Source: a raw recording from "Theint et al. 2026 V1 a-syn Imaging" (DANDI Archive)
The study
Lewy body dementias involve alpha-synuclein aggregates in cortical neurons and impaired visual perception. Thy1-jRGECO1a mice were injected in primary visual cortex (V1) with alpha-synuclein pre-formed fibrils, which seed aggregates, or a control solution, and imaged awake through a cranial window over the following months.

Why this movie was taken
It is one of many recordings of spontaneous or visually evoked activity, not chosen for what it shows. The mouse is awake and head-fixed, 6 months after injection; the file does not say which injection it got. Two-photon imaging of upper-layer V1. jRGECO1a is a red calcium indicator that brightens when neurons and their processes fire; it does not report aggregates. Left: fluorescence. Right: rise above each pixel's 30th percentile (dF/F), black 0% to white +69%; faint flickering grain is photon noise. By protocol, gratings drifting in one of 8 directions were shown to the opposite eye for 1 s, with 3 s gray between; onsets and directions are not in the file. 150 frames, 0.4 s apart (4 raw frames averaged), 0 to 59.6 s, an excerpt; 1.1 µm per pixel. Frames were rigidly aligned; motion in depth remains, and bleaching is uncorrected.

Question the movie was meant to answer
Which neurons and processes change in calcium signal while gratings are shown, when, and how strongly?

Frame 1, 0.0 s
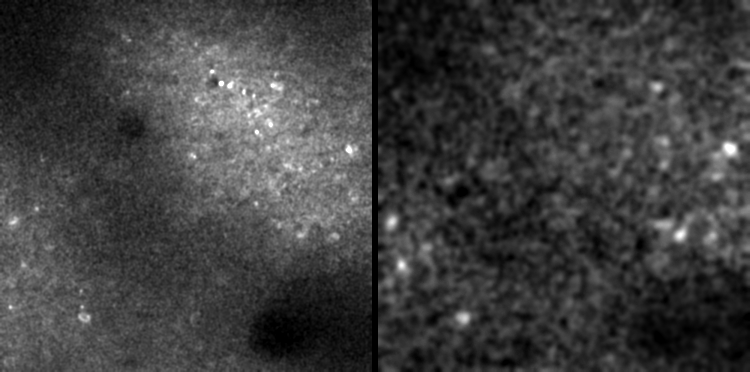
In this mouse's upper visual cortex, excitatory neurons carrying jRGECO1a sit among a dense felt of dendrites and axons, the neuropil. In V1 generally, thalamic and local inputs depolarise these cells. Spikes open voltage-gated calcium channels, and the indicator brightens within tens of milliseconds. In published Thy1-jRGECO1a lines it then loses half its signal in only 0.11 to 0.18 s (PMC6181368), so one 0.4 s frame can hold a whole brief response, and a cell can be bright in one frame and quiet in the next. Many V1 neurons prefer certain grating directions, so successive stimuli should recruit different small sets. The experiment asks whether seeded alpha-synuclein aggregates alter this activity; neither the aggregates nor this animal's treatment can be read here.

At this moment the neuropil as a whole is raised, about 12% above its typical level for the clip, and a handful of compact sites near the size of small cell bodies stand out further, strongest beside a bright punctum at the lateral edge of the neuropil. One is a ring about 12 µm across, probably a soma whose nucleus excludes indicator. The cluster of small bright puncta hardly appears in dF/F, so its brightness is mostly steady; this indicator is known to collect in neuronal lysosomes in V1 (PMC4846379), though lipofuscin is possible. The dark areas are probably shadows of overlying or passing vessels. Whether a grating is on is unknown, so these calcium rises could be evoked or spontaneous.

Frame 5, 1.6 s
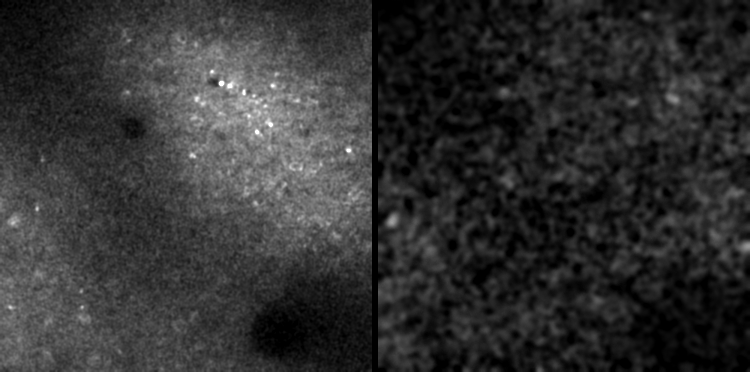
Calcium activity subsides over these 1.6 s, in the neuropil as well as in single cells. The strongest site, beside the bright punctum at the neuropil's edge, loses nearly all its rise within 0.8 s; a few other compact sites, including some next to the steady puncta, brighten around 0.4 to 0.8 s and then fade. The ring-shaped soma dims by 0.8 s, recovers at 1.2 s and is nearly at baseline by 1.6 s, while one probable soma on the opposite side stays modestly raised.

Brief bursts of spikes in separate cells, followed by calcium extrusion and buffering, would give this pattern. The diffuse neuropil signal falls from about 12% to 5% above its typical level over the same time, which would fit shared synaptic and axonal activity dying down. Some structures vanish as other ring-shaped somata come into view without a matching dF/F rise, so movement in depth may contribute to single sites. No coordinated response marks a grating onset.

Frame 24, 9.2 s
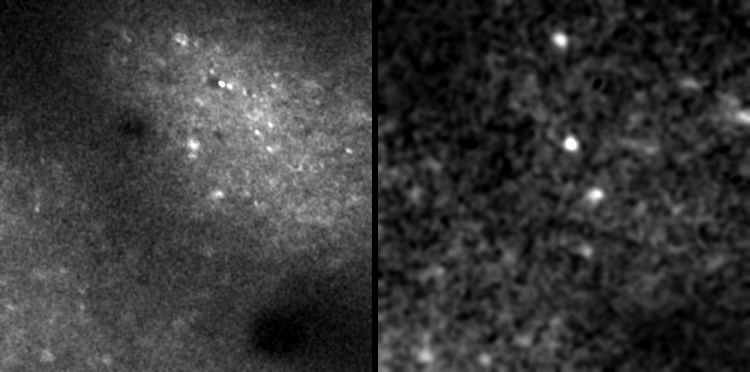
Activity returns as a sequence of brief, separate responses, with different small sets of probable neurons firing in turn. A weak diffuse rise in the lateral neuropil at 2.8 s fades by 4.0 s. A soma-sized site in the dim band then brightens strongly by 6.8 s, together with two somata in the dim tissue beyond it, peaks again at 8.0 s and falls to about half by 9.2 s. Since this indicator halves within 0.2 s in such mice (PMC6181368), a rise lasting over 2 s means repeated firing. A compact source among the lower puncta flashes at 7.2 s while the puncta on either side stay put, and a soma at the neuropil's upper margin joins at 8.0 s.

By 9.2 s three other soma-sized sites are strong. The middle one had already risen around 6.0 and 7.6 s, so it is firing in separate bursts. The uppermost coincides with a ring-shaped soma that was visible but near baseline at 1.6 s. The neuropil is also about 9% above its typical level, so the somata fire on a raised background of diffuse activity. A depth shift may alter the size of some rises, but such selective increases favour real spiking. A shared grating preference could explain their joint activity; so could spontaneous firing.

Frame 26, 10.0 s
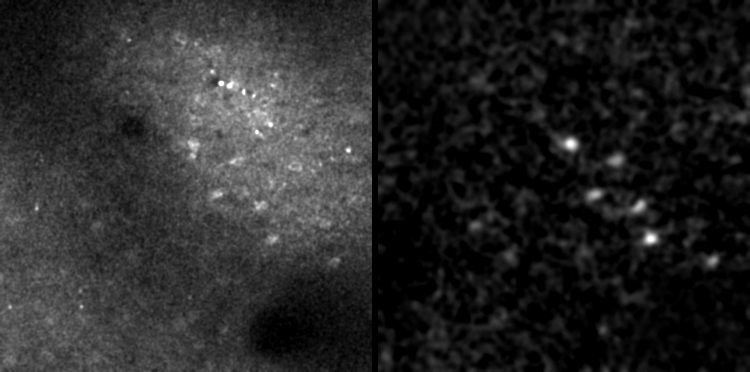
Activity passes from one small group of probable neurons to another within 0.8 s, while one cell stays active throughout. The uppermost soma holds its signal at 9.6 s and is much weaker by 10.0 s, whereas the middle cell remains strong, so it probably keeps firing. Along the bright neuropil's lower border, three soma-sized sites rise together at 9.6 s. At 10.0 s the one nearest the dark shadow has weakened, its neighbour has strengthened and the third holds. Shared input, perhaps from a grating, could recruit these cells together, but no known onset supports that.

The diffuse elevation of the neuropil subsides from 9.2 to 10.0 s, just as this second group fires, so the cells' responses are not simply copies of the background. A lateral site appears only at 9.6 s, and a neighbour of the middle cell dips and partly recovers; with an indicator this fast, single-frame changes like these can be brief spiking, although a depth shift could also contribute.

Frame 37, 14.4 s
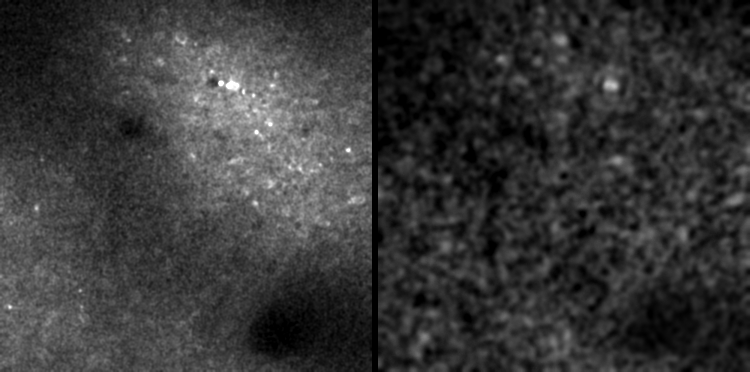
The active group falls silent almost together, and then the neuropil itself goes quiet. Five of the six soma-sized sites active at 10.0 s are near baseline by 10.8 s, and the middle cell follows by 11.2 s. The indicator's half-decay of 0.11 to 0.18 s in such mice (PMC6181368) easily allows so complete a loss, and the field is at its sharpest here, so a shared drive ending explains it without movement in depth. The middle cell rises again, more weakly, at 12.0 s and is gone by 12.8 s, probably a short second burst.

The diffuse signal falls 13% below its typical level at 11.2 s, recovers at 12.0 s, dips about as far at 13.6 and 14.0 s and jumps 9% above it at 14.4 s. The steady puncta keep their brightness through both dips while the tissue around them dims, which argues against a change in laser or detector; defocus would blur the puncta too. The swings are therefore probably synchronous calcium changes in axons and dendrites. Elsewhere in mouse V1, neuropil activity is coherent over at least 200 µm (PMC5519560). Whether a grating drives any of them cannot be told here.

At 14.4 s the strongest local rise swells beside the second punctum of the bright row while the first holds still, so a cell or process next to it is probably active. A ring-shaped soma nearby also rises modestly.

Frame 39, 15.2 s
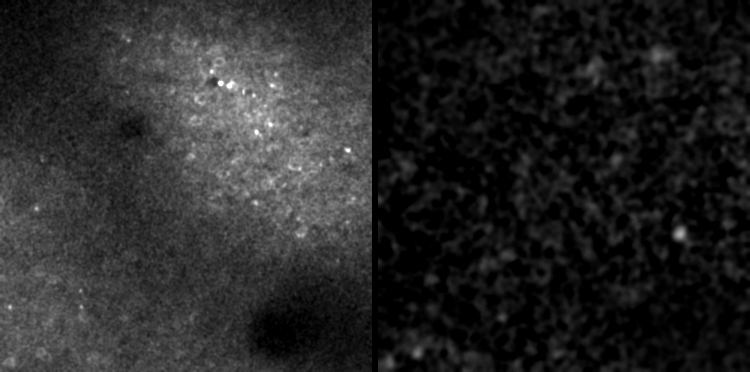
Activity narrows to one prominent probable neuron as the field-wide calcium elevation of 14.4 s subsides. A ring-shaped soma at the bright neuropil's lower border, above the large dark shadow, is near baseline at 14.8 s and strongly raised at 15.2 s. Calcium entry during a short burst of spikes would explain so abrupt and local a rise. Other ring-shaped somata sharpen alongside it with little or no dF/F rise, so refocusing alone is a weaker explanation, though it may enlarge the response.

A small site in the upper neuropil, weakly raised at 14.4 s, peaks at 14.8 s and is gone by 15.2 s, while another, deeper in the neuropil, stays modestly above its surroundings. The source beside the bright row shrinks over 0.8 s while the rest of the row stays in place, as expected when a brief calcium signal is cleared. The ring-shaped soma raised at 14.4 s is near baseline by 14.8 s, which this fast indicator allows for a brief response. Nothing here identifies a grating onset.

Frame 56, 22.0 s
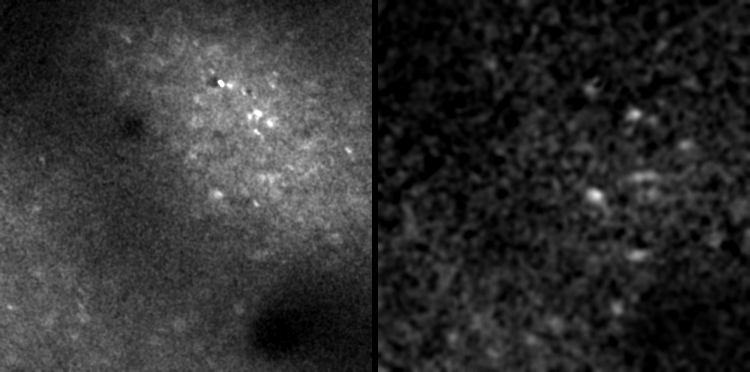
One probable neuron near the bright neuropil's lower border enters a long active period while others fire briefly around it. It is near baseline at 15.6 s, clearly raised by 17.6 s, strongest around 19.6 s, and stays well above its surroundings through 22.0 s. Repeated bursts would keep its calcium high for over 4 s, far outlasting a 1 s grating plus the indicator's rapid decay, so any evoked response must continue into gray or be joined by spontaneous firing. At 20.8 s the puncta look much as they did at 15.2 s, yet this cell is bright only at the later time, which favours real calcium entry over refocusing.

The soma prominent at 15.2 s is silent by 16.4 s. At 18.0 s a scattered group fires with the border cell: a site nearer the neuropil's edge, the middle cell of the earlier group, one in the upper lateral neuropil and a more lateral cell on the border. That lateral cell is near baseline at 19.6 s and returns stronger at 20.8 and 21.2 s, probably in separate bursts. A small site near the bright row is active at 19.2 s.

At 22.0 s several sites and the diffuse background rise together. The steady puncta lose about a sixth of their brightness, so movement contributes, especially to the streak-like site; the compact rise among the lower puncta could still be a cell starting to fire.

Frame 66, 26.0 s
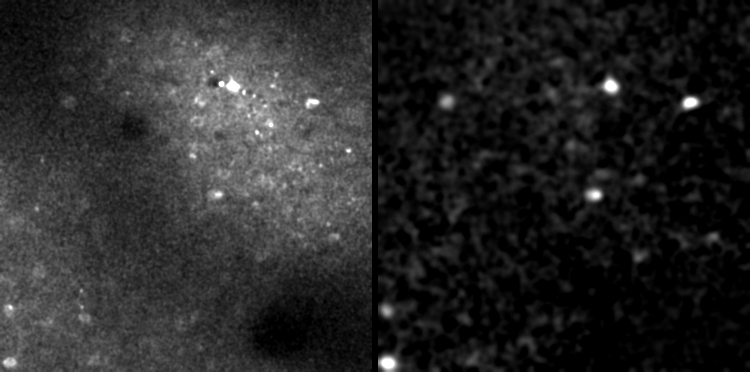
A second source joins the border cell in sustained firing, and the network then returns to brief activity in changing small groups. A compact cell or thick process among the lower puncta is strong from 22.4 to 24.0 s and wanes at 24.4 and 24.8 s, while the puncta on either side mostly stay in place; so long a signal from so fast an indicator means repeated spiking. The border cell's signal wanes after 22.8 s and is low from 23.6 to 24.8 s. A strong movement smears every punctum at 23.6 s, so that frame says little, but the puncta are sharp again at 24.0 s and the cell is still weak, so its firing probably did pause. It is strong again at 25.2 and 26.0 s.

The neuropil and many scattered soma-sized sites rise at 24.4 and 24.8 s, with steady puncta nearly unchanged, which points to shared drive. A ring-shaped soma just above the small dark shadow leads, peaking at 24.8 s. A cell just above the border cell strengthens at 25.2 s and is near baseline by 26.0 s.

By 26.0 s three new sites are strong: one beside the uppermost puncta, one more lateral, and a soma at the far edge, which had begun at 25.6 s. The puncta were similarly sharp at 25.2 s, so these abrupt rises probably reflect bursts of spikes. They could share input, evoked or spontaneous.

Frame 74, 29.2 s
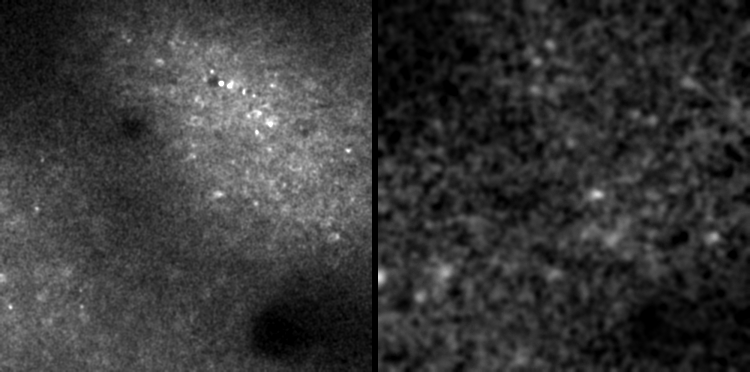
The active group falls quiet together, and the neuropil follows. The cells beside the uppermost puncta and farther laterally, the soma at the far edge and the border cell decline by 26.4 s and are near baseline by 27.2 s. The lateral cell and the far-edge soma lose more than half their rise in the first 0.4 s, the graded fall expected when bursts end and calcium is cleared. The diffuse signal drops about 9% below its typical level from 26.4 to 27.2 s while the puncta stay sharp and bright, so axons and dendrites across the field probably go quiet too. Shared input ending could explain the joint decline, but no stimulus timing confirms it.

Firing stays sparse until 28.4 s, when a ring-shaped soma at the lateral end of the lower border stands out alone, probably in a short burst; it is weaker at 29.2 s. The border cell then rises again, as do sites across the dim band, and the neuropil lifts by some 15% within 0.4 s. The steady puncta barely change, so this lift is probably renewed shared synaptic input rather than a change of focus.

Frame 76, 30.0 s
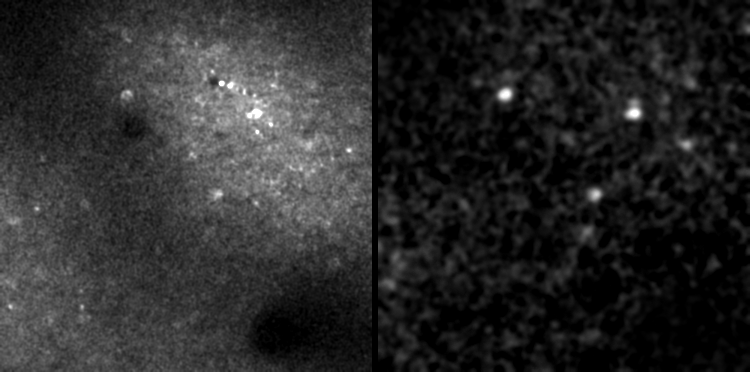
Activity contracts to a few compact sites as the diffuse rise across the neuropil and dim band, still present at 29.6 s, subsides by 30.0 s. The long-active cell at the lower border strengthens at 29.6 s and stays strongly raised at 30.0 s, probably through renewed bursts that top up its calcium. Its persistence while the background falls shows that this is not just a field-wide change. The ring-shaped soma at the lateral end of the border has faded, as expected if its short burst ended.

A different ring-shaped soma, just above the small dark shadow, goes from near baseline to strongly raised between 29.6 and 30.0 s. A burst of spikes is likely, but its outline sharpens as sites in the dim band vanish, so refocusing may enlarge the rise.

The equally strong site among the lower puncta is the source that was active from 22.4 to 24.0 s. It grows from 29.6 s while the puncta on either side keep their positions and brightness, so it is probably firing again, although the steady puncta dim a little at 29.6 s and a small depth shift may add to it. No grating onset can be inferred.

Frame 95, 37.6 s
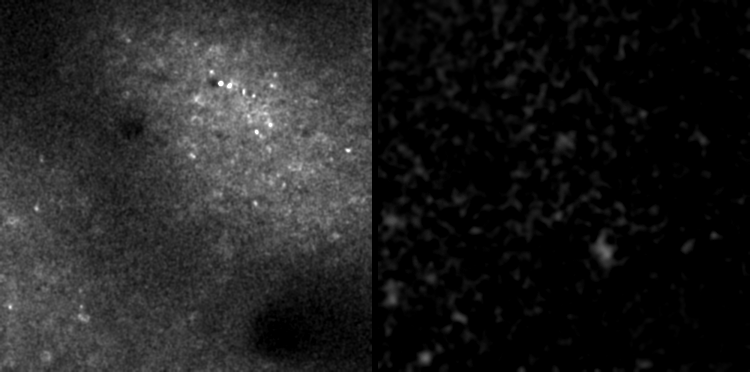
Firing passes through a few probable neurons while the long-active border cell falls quiet. It loses its signal by 31.2 s and shows no new burst through 37.6 s, so its repeated firing has stopped for now.

A source just lateral to the bright puncta row flashes at 30.8 s, and a ring-shaped soma in the neuropil beyond the dim band fires a series of bursts: strongly raised at 31.2 s, again at 32.4 s, and strongly a third time at 34.0 s, before a weaker signal at 35.2 s. Its ring stays visible in between, so repeated calcium entry and clearance explain this better than defocus. The soma above the small dark shadow is weak at 31.2 s, partly recovers at 32.4 s and fades. One cell at the lateral end of the border rises at 32.4 s, quiets, returns at 35.6 s with a neighbour nearer the edge, and is strongest at 36.4 s. A soma in the lateral neuropil is active at 37.2 s.

The neuropil lifts modestly at 32.4 s with the steady puncta unchanged, probably diffuse synaptic and axonal activity. By 37.6 s only weak sites remain, including a diffuse patch below the border, perhaps an out-of-focus soma or neuropil.

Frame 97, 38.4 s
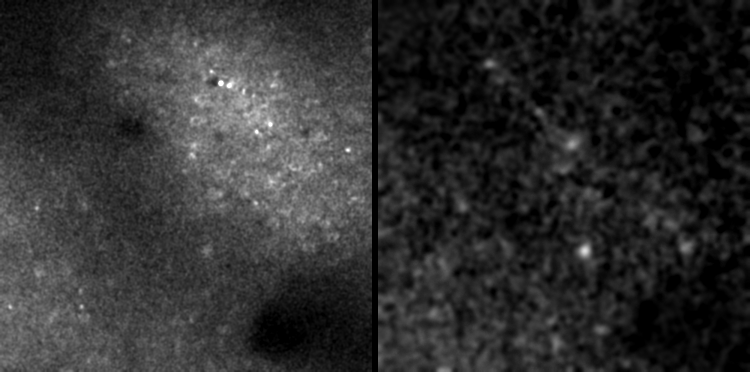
The small soma in the dim band below the bright neuropil, which had fired repeatedly between 6.8 and 8.8 s, probably fires again, going from near baseline at 38.0 s to the strongest calcium rise in the field at 38.4 s. It is not the diffuse patch seen at 37.6 s, which lay about 20 µm away and had faded while the main puncta stayed in place.

Also at 38.4 s, a faint, straight line of raised signal about 125 µm long crosses the upper neuropil, joining a compact site at its margin to a stronger one beside the small puncta at its border. Both ends match sites that were active at 8.8 s. The line is probably a dendrite or axon lying in the plane. Spikes could fill such a process with calcium within one frame, so neither the direction of spread nor a parent soma can be identified, and two cells on one line by chance cannot be excluded.

The background also lifts from 38.0 s. A ring-shaped soma in the dim tissue fades from view, but the steady puncta as a group hold their brightness, so a depth shift is at most a small part of this. Evoked firing remains unproven.

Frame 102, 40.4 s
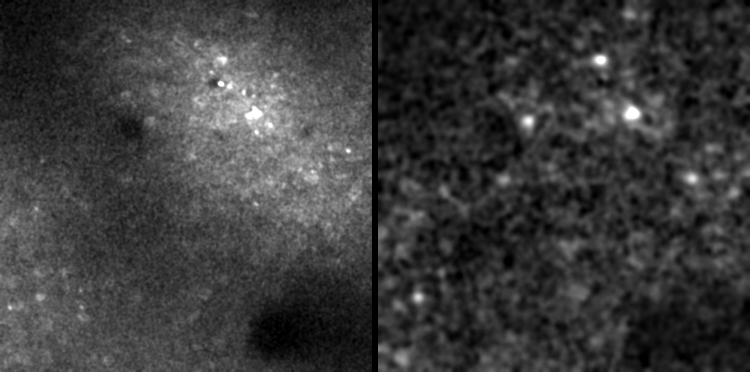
The source among the lower puncta, probably a cell or thick process, fires two apparent bursts. It is near baseline at 38.4 s, strongly raised at 38.8 and 39.2 s, weaker at 39.6 s, reduced to a diffuse patch at 40.0 s, and strong again at 40.4 s. Neighbouring puncta stay in place and separate, so calcium entry, clearance and renewed entry fit better than motion alone, though the steady puncta dim at 39.2 s and a depth shift could contribute there.

Around it, small groups take turns. Two sites in the lower neuropil rise at 38.8 s and fade over 0.8 s; one of them is the border cell that was active for so long up to 30.0 s. A soma in the dim tissue beyond the upper neuropil is active only at 39.6 and 40.0 s. A soma beside the small dark shadow rises at 40.0 s and strengthens at 40.4 s, when sites above the uppermost puncta and farther laterally join it. The neuropil lifts to about 9% above its typical level at the same time, so shared input is likely.

The dim-band soma of 38.4 s disappears within 0.4 s. With a half-decay of 0.11 to 0.18 s in such mice (PMC6181368), that is what one short burst should look like.

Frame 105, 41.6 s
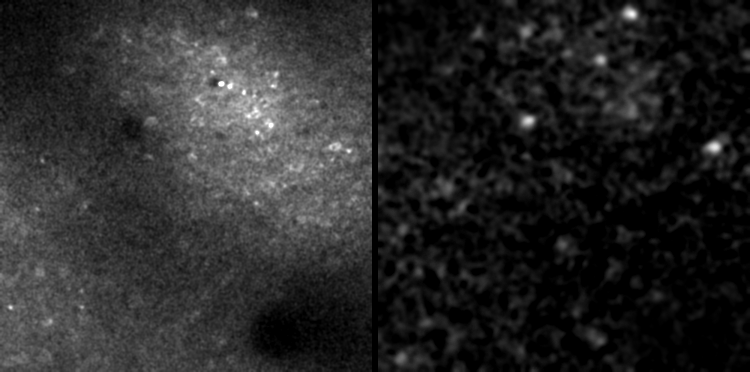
Active cells change over one by one as the diffuse rise across the field subsides. A ring-shaped soma in the lateral bright neuropil, beside a steady punctum, rises from a weak signal at 40.4 s to a clear one at 40.8 s and stays strong through 41.6 s, probably through repeated spikes. The more lateral site seen at 40.4 s, about 45 µm away, has faded by 40.8 s, so these are different sources. A cell at the upper margin of the neuropil, weakly active before, strengthens at 41.2 s and persists. The soma beside the small dark shadow weakens until 41.2 s and recovers at 41.6 s, while the site above the uppermost puncta declines.

The active source among the lower puncta stays strong through 41.2 s, then is reduced to a faint haze within 0.4 s. Its two flanking puncta stay put, and with this fast indicator the loss needs nothing more than an end to firing. It had been active in most frames since 38.8 s, like the border cell earlier, so sustained firing in single cells recurs in this field. No grating onset is identifiable.

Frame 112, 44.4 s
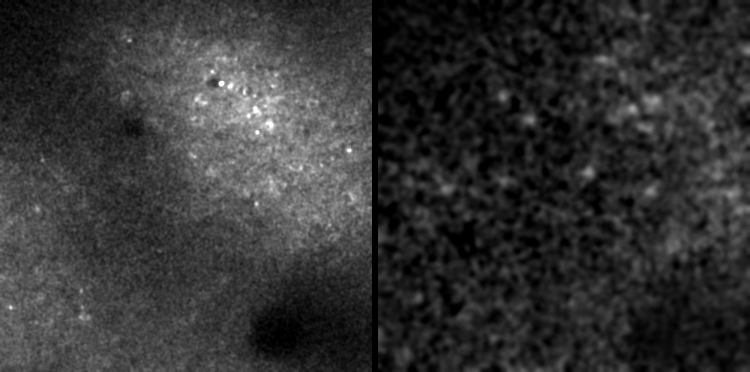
The cells active at 41.6 s fall quiet, the whole neuropil sinks with them, and the field stays subdued until a weak, broad rise returns. The ring-shaped soma in the lateral neuropil halves by 42.0 s and is lost by 42.4 s, as is the upper-margin cell; the soma beside the small dark shadow fades alongside, and the site above the uppermost puncta outlasts them by about 0.4 s. Ended bursts and calcium clearance explain this staggered loss. The diffuse signal drops to about 10% below its typical level at 42.0 s and about 14% below at 43.2 s, while the steady puncta keep their brightness, so this is probably a lull in activity across axons and dendrites rather than a fault of focus, excitation or detection.

Two compact sites in the lower neuropil stand out against that lull at 43.2 s, so brief firing there is likely. Both are near baseline at 43.6 s; the one nearer the dim band returns weakly at 44.0 and 44.4 s.

By 44.4 s the lateral neuropil lifts more than the rest, which could reflect shared synaptic input with a regional bias. Weak rises among the lower puncta, and at somata near the small shadow, appear at the same time.

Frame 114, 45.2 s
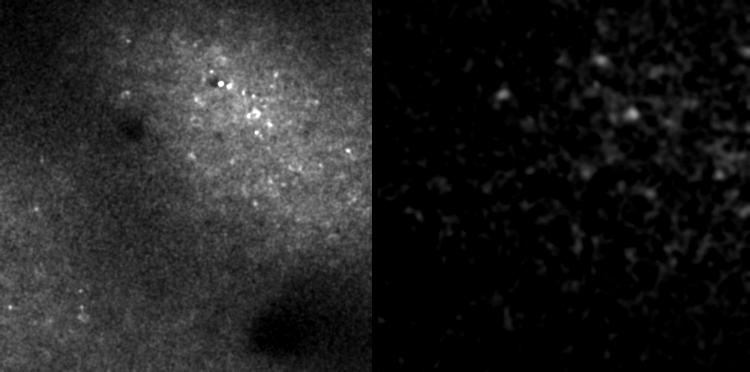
Firing narrows to a few compact sources as the field-wide elevation of 44.4 s collapses by 45.2 s. The collapse is uneven: tissue beyond the dim band falls to about 10% below its typical level while the lateral and bright neuropil stay near theirs, so diffuse activity lingers on one side. The ring-shaped soma above the small dark shadow, probably the cell active at 30.0 s, strengthens by 44.8 s and stays raised at 45.2 s while the tissue around it goes dark. A short burst of spikes fits this better than refocusing. A site between this soma and the bright neuropil fades by 44.8 s.

In the upper neuropil, a soma-sized site that was weak and spread out at 44.4 and 44.8 s becomes compact and stronger at 45.2 s; it lies where a cell above the uppermost puncta fired from 40.4 to 42.4 s, so renewed firing is likely. The source among the lower puncta also strengthens and persists, with its flanking puncta in place, probably in another weak burst. No response identifies a grating onset.

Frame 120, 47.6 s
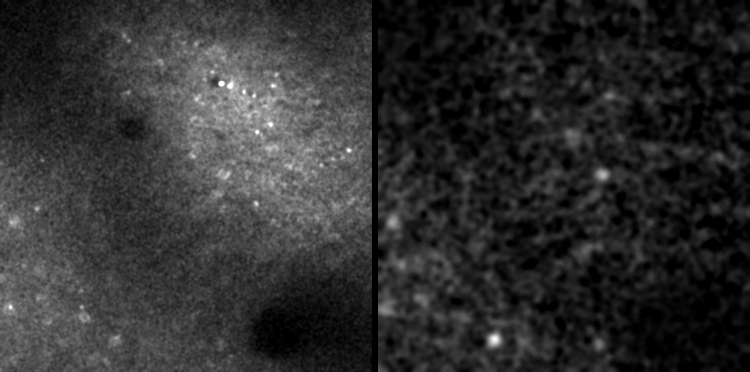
Firing shifts from the bright neuropil to probable neurons in the dim tissue on the opposite side of the dim band. There a ring-shaped soma near the lowermost puncta, which had burst repeatedly between 31.2 and 34.0 s, rises weakly at 46.0 s, is near baseline at 46.4 s, then is clearly raised at 46.8 and 47.2 s. By 47.6 s its rise has about halved although its ring stays visible, so a brief burst and calcium clearance fit better than defocus. The cell above the uppermost puncta fires briefly over the same frames.

At 47.6 s three other somata rise within one frame: the strongest about 40 µm from that ring, one at the far edge and one in the lower neuropil. The neuropil lifts by about 10% within that frame, most in the dim tissue, with the steady puncta unchanged. Shared input could recruit both the somata and the diffuse signal, although somata that come into view in the fluorescence leave some room for a depth shift.

All three sites of 45.2 s are near baseline by 45.6 s, a loss this fast indicator allows once firing stops.

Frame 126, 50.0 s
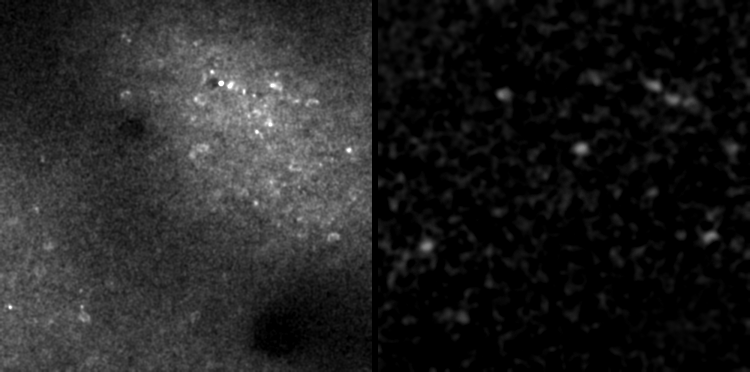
Activity passes through two successive groups of probable neurons as the diffuse background rises, then falls. The far-edge soma peaks at 48.0 s and declines through 48.8 s, as a short burst followed by calcium clearance would. At 48.4 s, with the neuropil about 9% above its typical level, three sites rise together: one in the upper lateral neuropil and two near its lower border. The border pair consists of the long-active cell of 17.6 to 30.0 s and its neighbour, the middle cell of 9.2 s; both were also active together then, and at 18.0 s. Such repeated pairing could reflect common input or similar tuning. The pair stays strong at 48.8 s but is nearly lost by 49.2 s.

By then the ring-shaped soma above the small dark shadow, two sites among and beside the lower puncta, and a soma in the dim tissue are strong. Shared input could recruit such groups, but several rings sharpen as these rises appear, so a depth shift may contribute. The shadow soma and the dim-tissue cell then fade through 50.0 s while their outlines stay visible, which favours calcium clearance over defocus. The border site at 50.0 s lies about 13 µm from the earlier one, so it is probably a neighbouring cell. No grating onset is identifiable.

